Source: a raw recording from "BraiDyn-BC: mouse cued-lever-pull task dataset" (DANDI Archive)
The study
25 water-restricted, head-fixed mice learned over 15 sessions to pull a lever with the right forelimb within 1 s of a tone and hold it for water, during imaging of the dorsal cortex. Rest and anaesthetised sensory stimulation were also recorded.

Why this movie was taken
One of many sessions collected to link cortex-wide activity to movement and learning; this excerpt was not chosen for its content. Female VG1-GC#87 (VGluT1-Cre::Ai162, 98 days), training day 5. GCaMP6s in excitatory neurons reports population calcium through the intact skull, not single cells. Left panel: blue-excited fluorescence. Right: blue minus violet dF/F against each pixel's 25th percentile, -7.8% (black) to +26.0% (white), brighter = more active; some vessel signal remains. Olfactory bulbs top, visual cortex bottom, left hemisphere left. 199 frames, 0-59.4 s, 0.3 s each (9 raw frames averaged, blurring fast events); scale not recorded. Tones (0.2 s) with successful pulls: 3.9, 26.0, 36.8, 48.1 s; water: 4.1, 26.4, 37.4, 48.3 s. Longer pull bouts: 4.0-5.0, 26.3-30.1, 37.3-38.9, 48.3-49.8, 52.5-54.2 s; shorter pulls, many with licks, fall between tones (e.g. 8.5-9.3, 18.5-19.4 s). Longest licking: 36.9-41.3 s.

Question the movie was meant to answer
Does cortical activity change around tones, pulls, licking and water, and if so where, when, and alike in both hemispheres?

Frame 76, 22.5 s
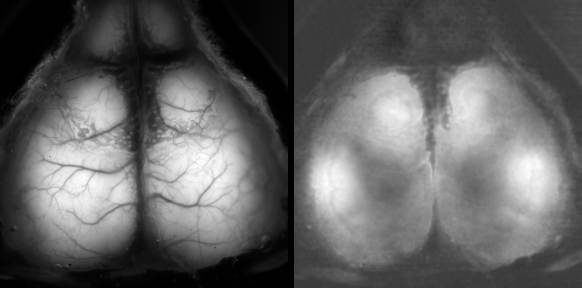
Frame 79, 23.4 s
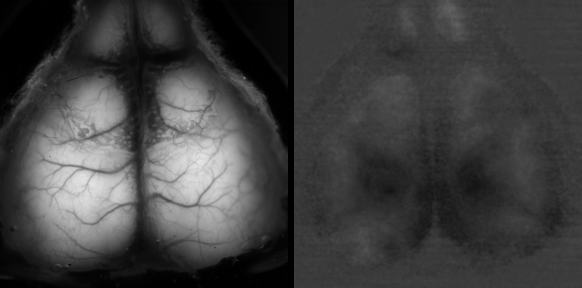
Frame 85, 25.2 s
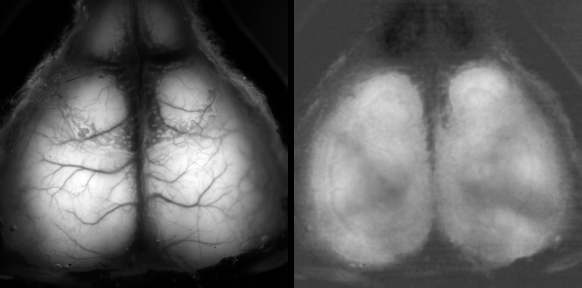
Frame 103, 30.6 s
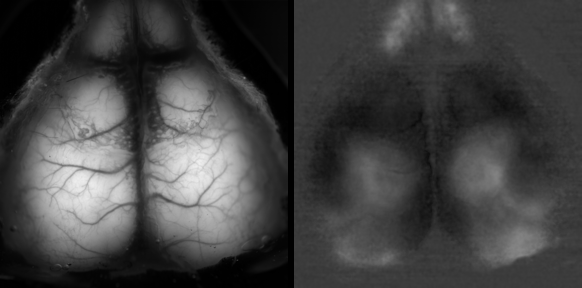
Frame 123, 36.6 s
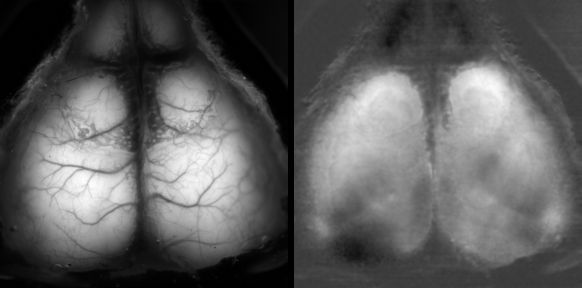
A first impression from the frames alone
A medial frontal disc and the probable barrel area seem to switch on and off as a pair, opposite to the limb and trunk patches. Frames: at 22.5, 43.8 and 57.6 s the medial frontal disc and lateral area are strong together while the central patches lag. At 27.0 s, during a held pull, the same two places are quiet holes inside otherwise active cortex, and similar paired quieting is seen at 39.0 and 49.2 s. The holes suggest selective withdrawal, not merely weaker overall drive. Established knowledge: barrel and frontal whisker-motor cortex are strongly connected. Inference: the mouse may alternate between whisker sampling when still and limb-body processing while pulling or drinking, with one circuit gated off by the other. Whisking was not among the supplied events.

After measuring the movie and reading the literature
Whisker touch and frontal areas activate together
In mice pulling a lever, a small frontal spot and the probable whisker-touch area on both sides of the brain brighten and fade together, most clearly in one mouse, usually peaking as a movement starts, while the limb areas peak slightly later.

What cannot be tested comes first. No whisker record, atlas overlay or whisker map of this mouse was available, so 'whisker' is an inference; and a test of active shut-off came out mostly against it.

The pair itself is real. In 6 of 6 named frames the frontal disc and the lateral area are bright or quiet together, on both sides. With the global signal and broad gradients removed they correlate at 0.90, against a time-shift maximum of 0.32. Placing the disc in one half of a clip and testing it in the other, 10 of 12 half-clips from six movies and four mice pass: 6 of 6 in this mouse, 4 of 6 in the others. It appears in lick-free rest and in one anaesthetised mouse, so it does not need the task. It is not exclusive: medial retrosplenial cortex follows both areas at 0.70-0.73 in the main clip, and other frontal or limb pairs are as tight after mean removal.

The nearest opened paper already reports barrel-motor synchrony at r about 0.9 raw and 0.7 after global regression; another links single barrel neurons to motor cortex on both sides.

The opposition to limb/trunk cortex is weaker than it looked. Raw correlations are positive; negative values come from removing the mean or local background, and after mean removal they are strong in only one of four mice. Order in time explains much of it. Disc minus centre falls after pull onset in 48 of 60 onsets (12 against). The disc peaks before the centre in 33 of 42 onsets in mouse #87 but only 9 of 18 in two other mice. The bright-pair frames coincide with or just precede pulls, so sampling 'when still' is unsupported.

The holes are relative. Both local contrasts fall in 17 of 18 held pulls, but both areas fall in absolute terms in only 6 of 18, all in mouse #87, and in 0 of 8 holds of the other mice; the disc's mean never drops below baseline. One circuit gating another is therefore not shown.

Artefact is unlikely for the pair: blue light alone gives 0.90 in both halves of the main clip, and the reconstructed violet signal is a few percent. Nine-frame averaging and slow GCaMP6s could distort the sequence, and each clip is one minute.

The source's Fig. 7 text describes a related pull-aligned order but not this pairing in the passages read. What is left as new is a modest timing detail, mainly from one mouse.

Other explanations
1. Active gating of the whisker circuit by the limb/body state (about 10%). For: local contrast of both areas falls in 17 of 18 held pulls in four task movies. Against: both fall in absolute terms in only 6 of 18 (6 of 10 in mouse #87, 0 of 8 in the other two mice); hold mean is below baseline for the disc in 0 of 18 and for the lateral area in 2 of 18. Raw correlations with central are positive.
2. Opposition created by subtracting a mean or local surround (about 70% as a contributor): raw data are not opposed in any of six movies.
3. Whisker sampling when still, alternating with movement: 0 of 3 bright-pair frames falls clear of a listed pull (two coincide, one is 0.4 s before). Whisking untested.
4. Frontal disc is licking/forelimb premotor rather than whisker-motor (about 20%): present at rest without licks, but no map identifies it.
5. A wider medial/arousal network including retrosplenial cortex (about 20%): supported by r 0.70-0.73 in the main clip; weak in the anaesthetised mouse (-0.02 to 0.26).
6. Projection, averaging or excerpting. Wide-field signal sums depth and scattered light, and high-pass filtering can link places that share gain; residual correlation after GSR, crossed hemispheres and blue-only agreement argue against this for the pair. Averaging 9 frames to 0.3 s with slow GCaMP6s could blur or alter the sequence. A 60 s excerpt cannot give rates; the opened clips are one minute each. Vessel, motion or display artefact: under 5%.

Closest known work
Nearest: PMC5438099 (opened in passages). GCaMP6 seed maps show synchronous barrel and motor cortex, r about 0.90 without GSR and 0.70 with it. Same: the pairing, at similar size. Differs: spontaneous activity, one mouse, no lever task. Left as new: only the order around pulls and the relative holes during holds, seen mainly in mouse #87.
PMC5328594 (passages): single barrel neuron spikes linked to barrel and motor cortex of both hemispheres. Same: bilateral pair. Differs: spike-triggered, no pulls.
PMC5196025 (passages): wM1 receives dense wS1 input and contributes to whisking initiation; wS1 inactivation reduces wM1 firing and whisking. Same: circuit. Differs: electrophysiology with filmed whiskers.
PMC8285666 (passages): wide-field, wS1 then wM1/wM2, later limb/trunk, correlated with movement. Same: similar order. Differs: whisker-evoked, delayed licking.
PMC9671502 (passages): self-initiated lever pulls; limb cortex most informative. Differs: no whisker pair in passages read.
PMC12307678 (source, parts read): see above.
PMC10860602, PMC6859494: search results only, not opened.

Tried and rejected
Raw correlation alone: dominated by shared signal (0.74-0.98). GSR alone: broad frontal maps and forced negatives. Individual peak times around pulls within a wide window: noisy, some belong to neighbouring bouts; recounted in a shorter window. Whisker-stimulation localiser: failed. Shifted disc ROI in rec_16130939: missed; the independent half-clip ROI there passed in one half and failed in the other. Absolute change during holds: inconsistent, 6 of 18. Correction to my first draft: rec_16131129 does show the relative holes, in 4 of 5 holds; one hold goes the other way.

